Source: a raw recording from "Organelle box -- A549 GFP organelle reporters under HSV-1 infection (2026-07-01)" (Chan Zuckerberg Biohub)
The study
Live A549 human lung adenocarcinoma cells, each well carrying one GFP-tagged organelle marker, are filmed uninfected or infected with mCherry-tagged herpes simplex virus 1 (HSV-1) at MOI 3, on a spinning-disk confocal.

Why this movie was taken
It is one of 9 uninfected control fields (well A4) for the ACTB marker; 16 infected fields come from well B4. Nobody chose it for what it shows, and it may be uneventful. Four panels show one field: top left, GFP-tagged ACTB (actin cytoskeleton); top right, label-free phase reconstructed from brightfield, one plane; bottom left, the virus's mCherry channel, one plane; bottom right, Hoechst (DNA), one plane. No virus was added to this well. Seven frames, at 0, 3, 6, 9, 12, 15 and 18 h after virus was added to the infected wells; 0.351 µm per pixel. GFP is a maximum projection that may not span the cells' whole depth. Fluorescence is reduced in size, with gamma 0.7 and fixed contrast; the brightest parts can saturate. Bleaching, drift and focus are uncorrected. Cells can move, divide or detach unseen between frames. Fields of one well may overlap and are not independent replicates.

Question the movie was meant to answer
Without virus, what do the cells, their actin marker and their nuclei do over 18 h, as a baseline for the infected wells?

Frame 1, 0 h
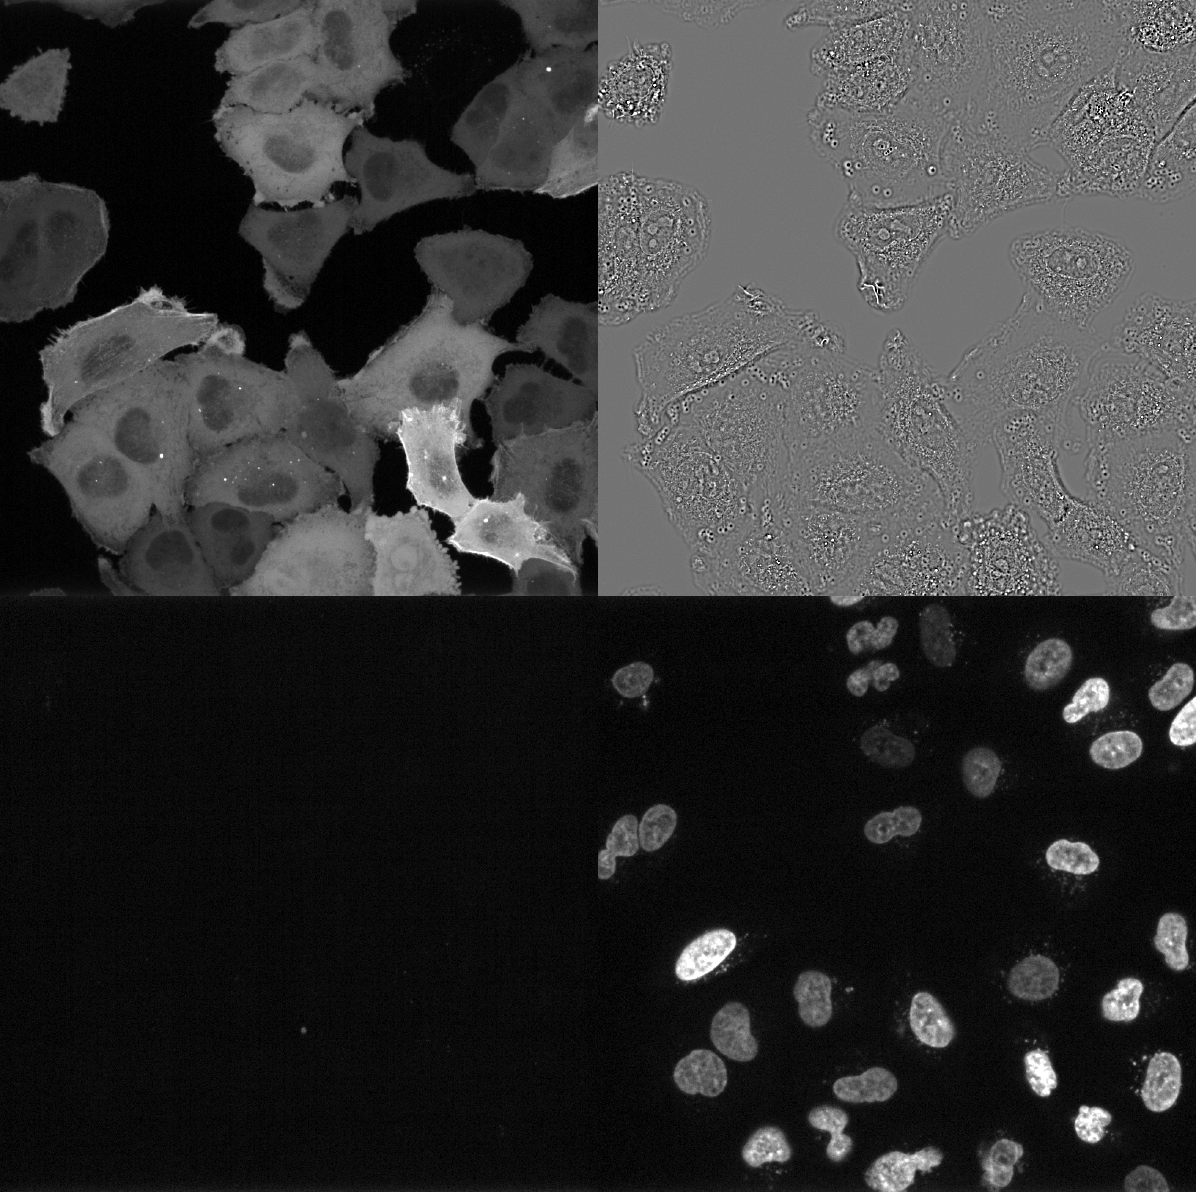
These A549 cells, a lung adenocarcinoma line of alveolar epithelial origin, are adherent and motile, growing as loose islands with open substrate between them. Their shape depends on actin, which cycles between soluble monomer and filaments: branched networks push out lamellipodia, bundles form spikes and stress fibres, and myosin II pulls on the cortex and adhesions. GFP-ACTB reports both pools, so the smooth cytoplasmic signal is probably largely monomer and short filaments. HSV-1 is known to remodel actin and nuclei; this virus-free well shows what they do without it.

The cells are spread and in interphase. GFP-ACTB fills the cytoplasm, is weaker in most nuclei, and concentrates in spiky or ruffled free edges, most strongly in two small, neighbouring cells and along the border of an elongated cell at an island's edge. Cell-to-cell brightness probably reflects uneven expression of the tagged actin as well as cell thickness. At the extreme, a flat cell between the two upper islands carries almost no GFP: phase and Hoechst show its body and nucleus where the actin channel looks empty. Truly bare substrate is therefore nearer a fifth of the field than the third that lacks GFP. The few bright puncta could be actin patches or tagged-protein aggregates.

Hoechst shows intact nuclei with no clear mitotic figures. Several are lobed or dumbbell-shaped, so irregular nuclei exist here without infection. Faint specks beside many nuclei may be dye in lysosomes or mitochondrial DNA. The mCherry channel is empty but for one speck, as expected.

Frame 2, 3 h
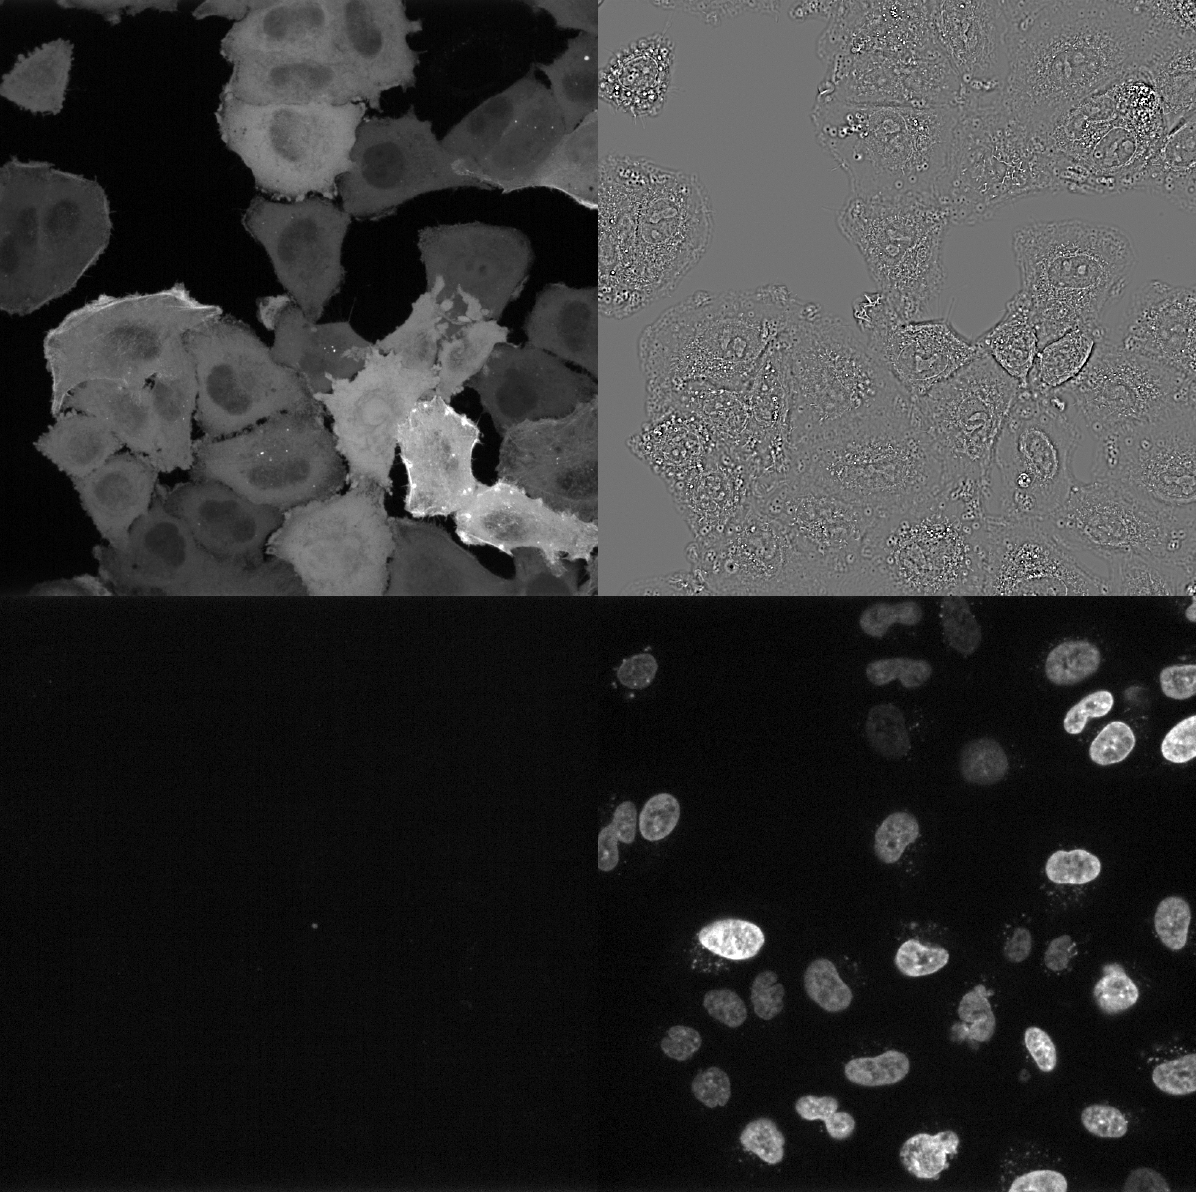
The culture is cycling: three cells appear to have divided unseen between frames. In the lower-left island, two large nuclei have been replaced by four smaller ones in smaller cells, and in the central island a single round nucleus has given way to a small, dim pair. That central pair still has thick, refractile borders and ragged GFP-ACTB-rich protrusions, as expected of daughters respreading after the actomyosin cortex rounded the mother and a contractile ring split it. Three divisions among about 30 cells in 3 h roughly fits a doubling time near a day.

Actin also drives shape change in interphase cells. The elongated island-edge cell has broadened into a fan with a GFP-ACTB-rich outer rim, probably from lamellipodial spreading. A bright cell with an irregular nucleus now sits between the islands' members, probably having migrated up from below. One dumbbell nucleus has become kidney-shaped, so some lobing is reversible deformation. The mCherry channel remains essentially empty.

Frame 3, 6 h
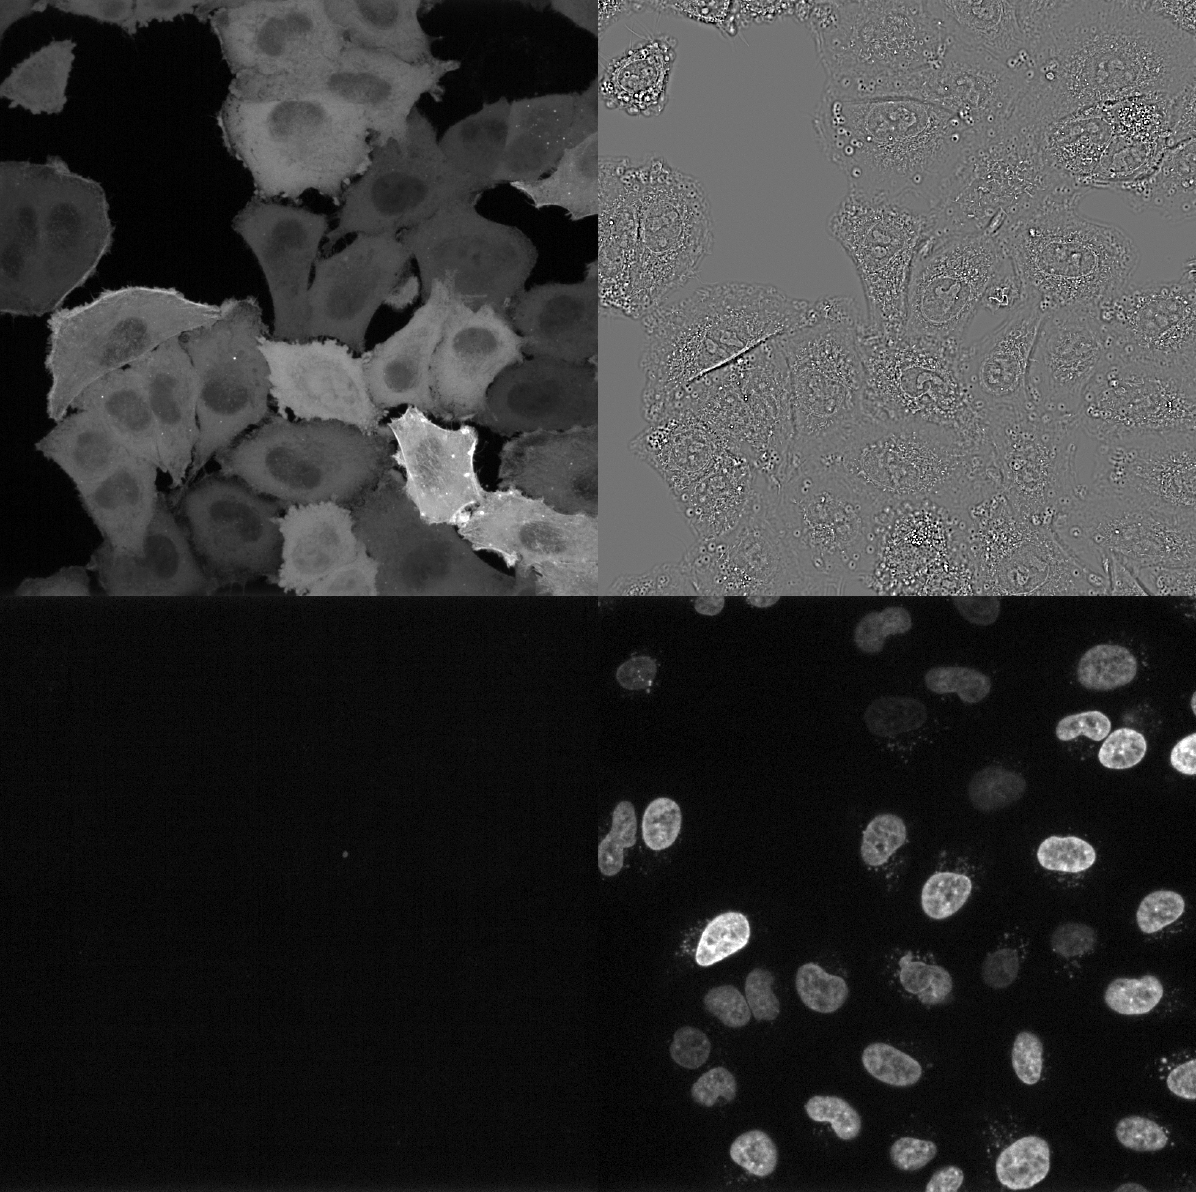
The central daughters have completed respreading and probably entered G1: both have flattened, their ragged protrusions have become broader edges, and their nuclei have grown from about 90 to 140 µm² while becoming dimmer in Hoechst. Their summed Hoechst signal is nearly unchanged, as expected when the same chromatin decondenses and spreads through a growing nucleus. This strengthens the earlier call of division. A further division probably occurred near the lower edge, where a cell with one large lobed nucleus has been replaced by spiky, similarly GFP-ACTB-bright cell material containing two smaller nuclei.

Migration is closing the space between islands. One cell has moved up into the gap, its indented nucleus becoming oval, while a cell in the upper island extends spiky, actin-rich protrusions toward the flat cell that lacks GFP. That border looks like a free edge in the actin channel but faces, and may overlap, a neighbour visible in phase. The isolated mCherry speck shifted with the gap-filling cell, so it is probably an autofluorescent granule or attached debris, which is useful background for the infected wells.

Two other irregular nuclei have smoothed into kidney shapes, whereas the cell with the folded nucleus has moved on with its folds intact: some irregularities are transient, others persist.

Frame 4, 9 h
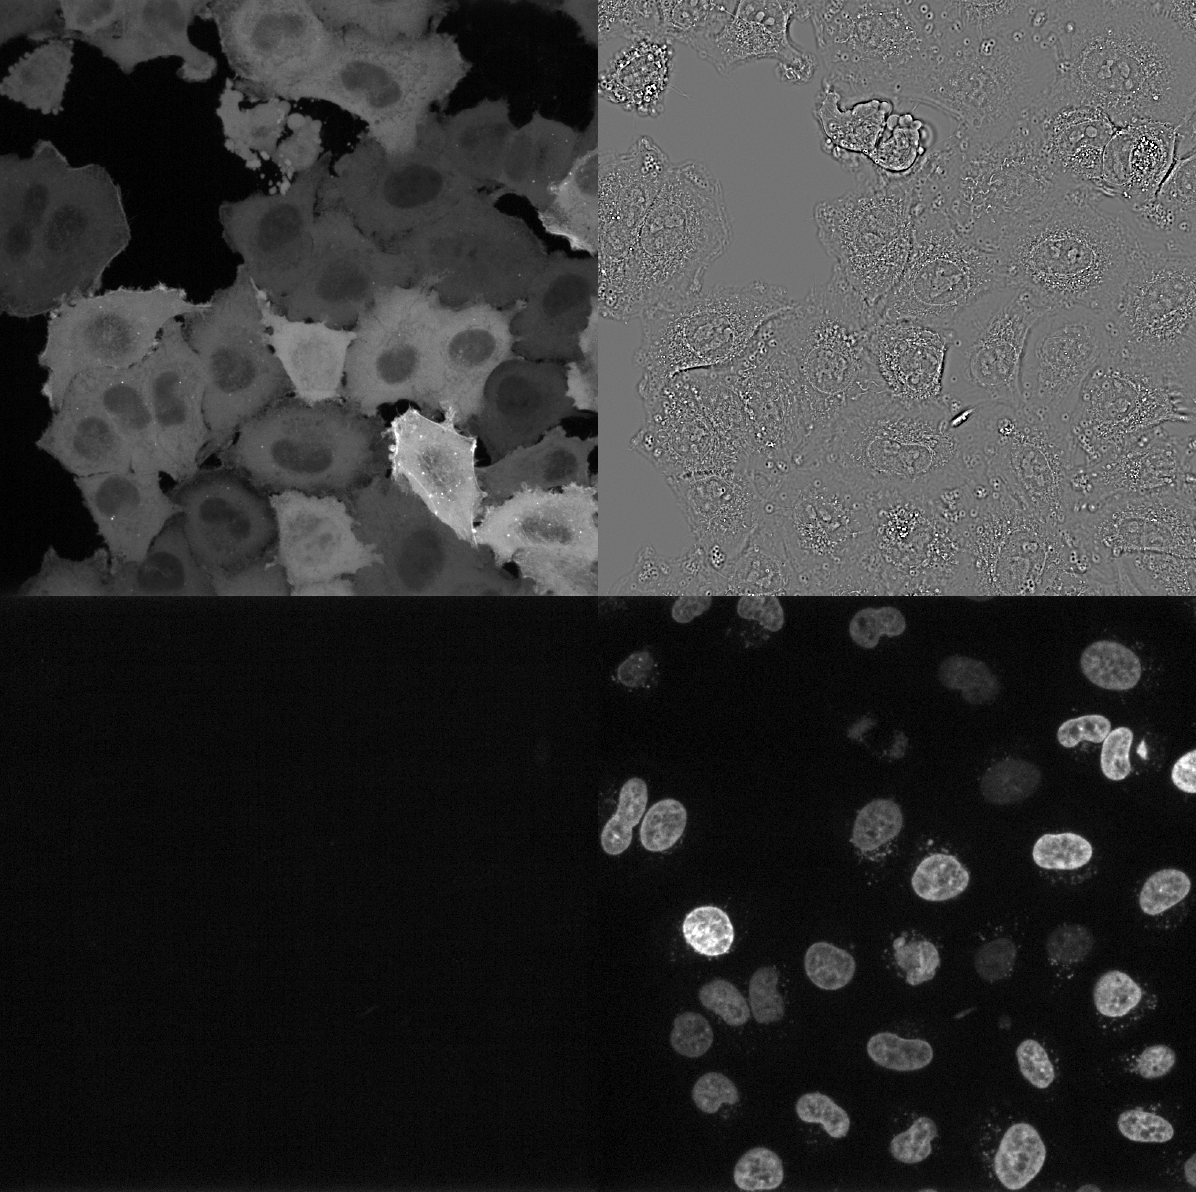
The cell at the exposed edge of the upper island has lost its broad adhesion and rounded into two blebbing lobes, bright-edged in phase. Each holds a dim Hoechst mass where there was one large nucleus, so this is probably a late division, with actomyosin pressure driving blebs where cortex detaches from membrane. The scattered GFP-ACTB-positive blebs could instead mean apoptosis, although the chromatin lacks bright, compacted fragments. Respreading would confirm division.

A better candidate for death lies to the right. A small, very bright Hoechst fragment has come into view in a granular body pressed against a nucleus, which has bent into a kidney shape around it. The granular body was already there in phase, with only an out-of-focus Hoechst blur, so this is probably an older corpse entering the focal plane. It glows faintly in the mCherry channel although there is no virus.

The central daughters have spread into a broad sheet, and dim neighbours have closed the space above, so migration and spreading are sealing the islands. The folded-nucleus cell has instead contracted to a compact wedge, trailing a thin GFP-ACTB strand that is probably a retraction fibre. The fan-shaped cell has lost its continuous actin-rich rim while its nucleus has rounded, from relaxed edge tension or preparation for mitosis.

The mCherry speck has faded almost to background beside the gap-filling cell's nucleus, probably by leaving the focal plane. A faint new streak coincides with a refractile rod, also faint in Hoechst, so it is probably debris.

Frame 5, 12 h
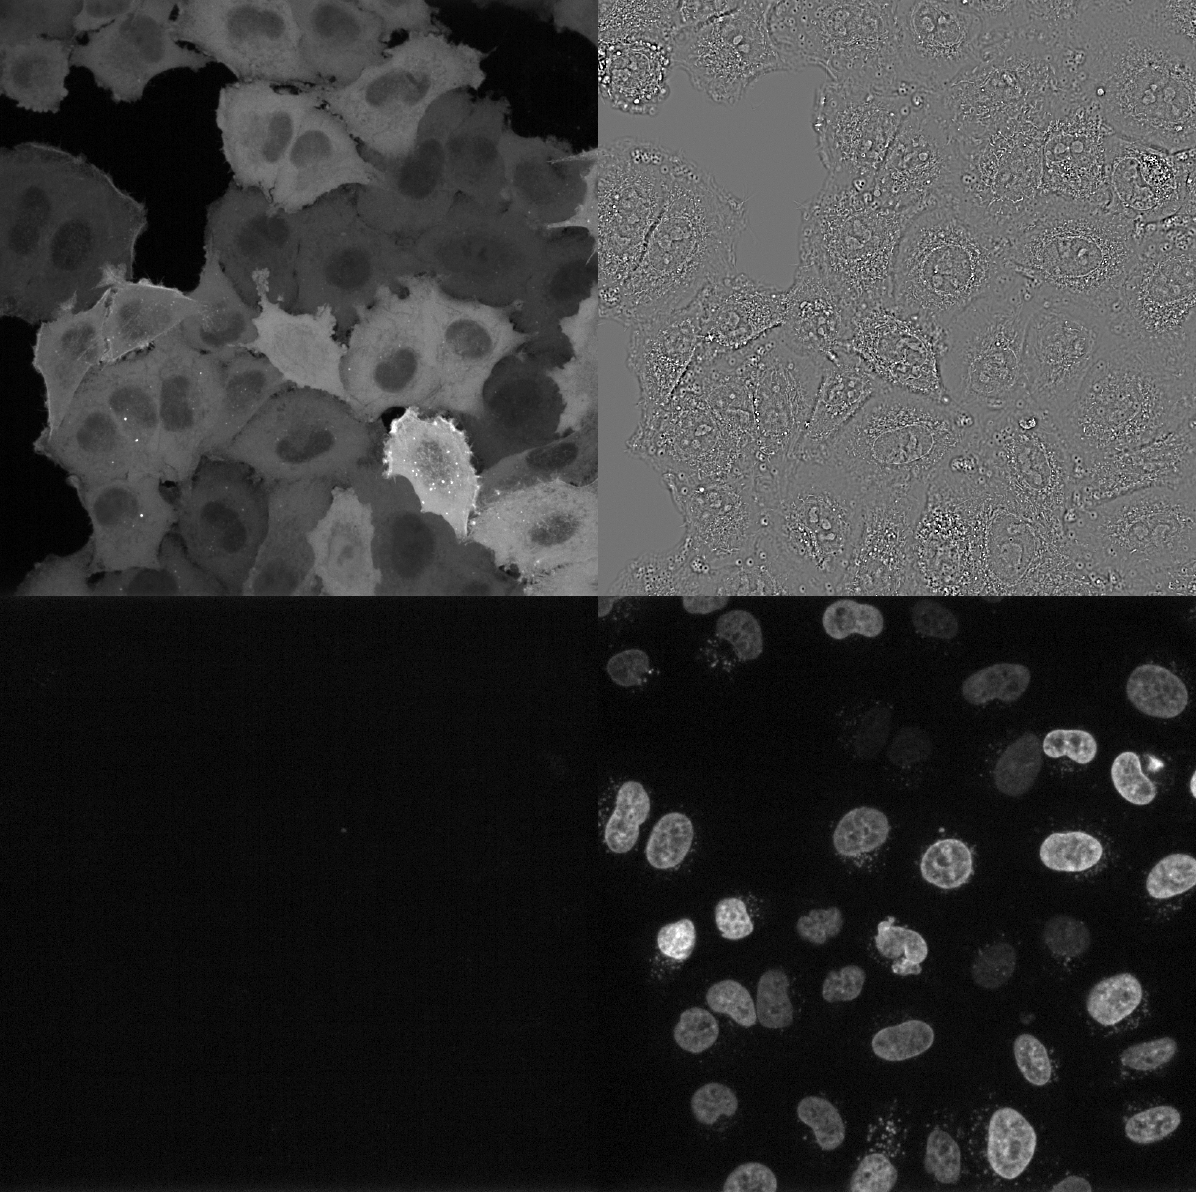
The blebbing cell at the upper island's edge has survived and finished dividing: two flattened, closely apposed daughters have respread with fine GFP-ACTB spikes at their free edges, each around an intact, dim nucleus. This settles the 9 h ambiguity against apoptosis; its blebs were probably cortical blebbing during mitotic exit.

Two more divisions probably occurred unseen. The fan-shaped cell's large, Hoechst-bright nucleus, about 240 µm², has been replaced by two of about 135 µm² in separate cells with GFP-ACTB-rich borders, each carrying about half its Hoechst signal. A neighbouring round nucleus has become two small, dimmer ones. The fan cell's rim loss and nuclear rounding at 9 h therefore fit preparation for mitosis better than a simple loss of tension.

The compact wedge-shaped cell has respread into a spiky, elongated form, so its contraction was reversible. Its nucleus is now more deeply lobed, with bud-like ends, possibly reflecting a weak lamina or an earlier faulty mitosis.

The dense Hoechst fragment still sits in the hollow of the kidney-shaped nucleus, with its faint mCherry-channel glow. The tiny mCherry speck is again distinct beside the gap-filling cell's nucleus, as expected of a granule carried by that cell and passing in and out of focus. The rod has gone, supporting debris.

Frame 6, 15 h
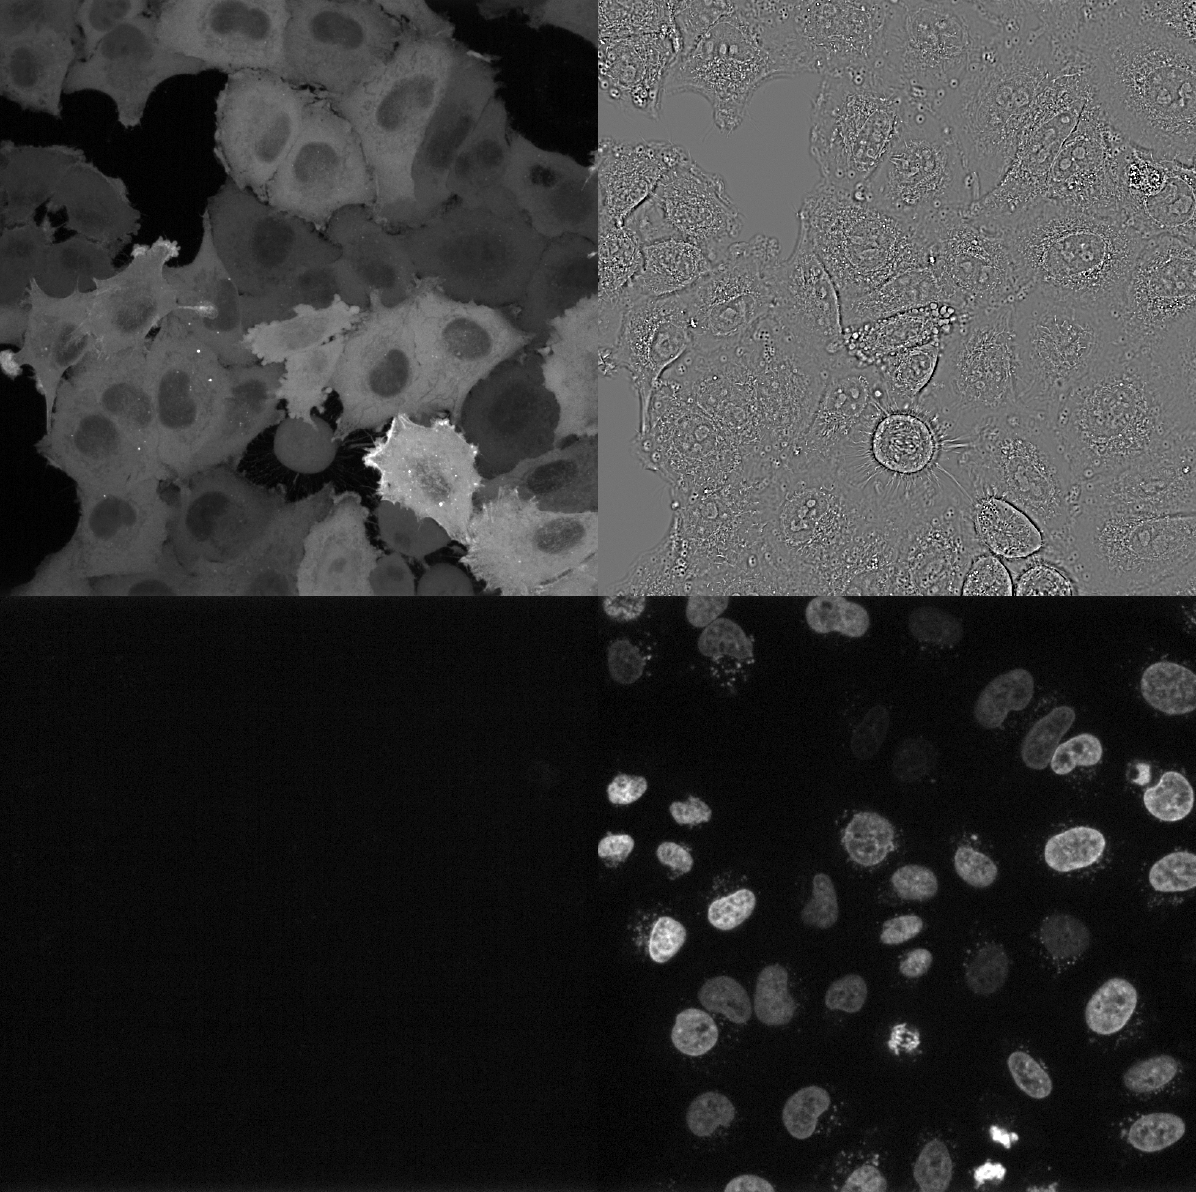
Division dominates this interval, and mitosis is now caught directly. A cell in the lower centre has rounded up with condensed, irregularly arranged chromosomes, probably in prometaphase. Its cortex has pulled into a sphere while radiating retraction fibres keep it tethered; in other cultured cells such fibres preserve a memory of the interphase footprint and guide daughter respreading (PMC7614879). Near the lower edge, a large nucleus has been replaced by two compact, very bright chromatin masses in rounded partners, consistent with telophase.

Four more divisions probably finished unseen: both large nuclei of the left-hand cells and the round nucleus of the gap-filling cell have each become a pair, as has the folded nucleus. The four left-hand daughters are still small, about 90 µm², with ragged actin edges and gaps between them. The folded nucleus did not prevent division, and its daughters' smoother nuclei suggest that rebuilding the envelope reset the shape.

The fan cell's daughters have smoother, slightly larger nuclei, fitting G1 entry.

The dense Hoechst body now lies in a dark hole in its neighbour's GFP-ACTB and still glows faintly in the mCherry channel. Telophase chromatin that is brighter in Hoechst shows no such glow, so this is probably autofluorescence of a corpse rather than Hoechst bleed-through. That channel is otherwise nearly empty, so rounding and condensed chromatin here are mitotic baseline, not viral effects.

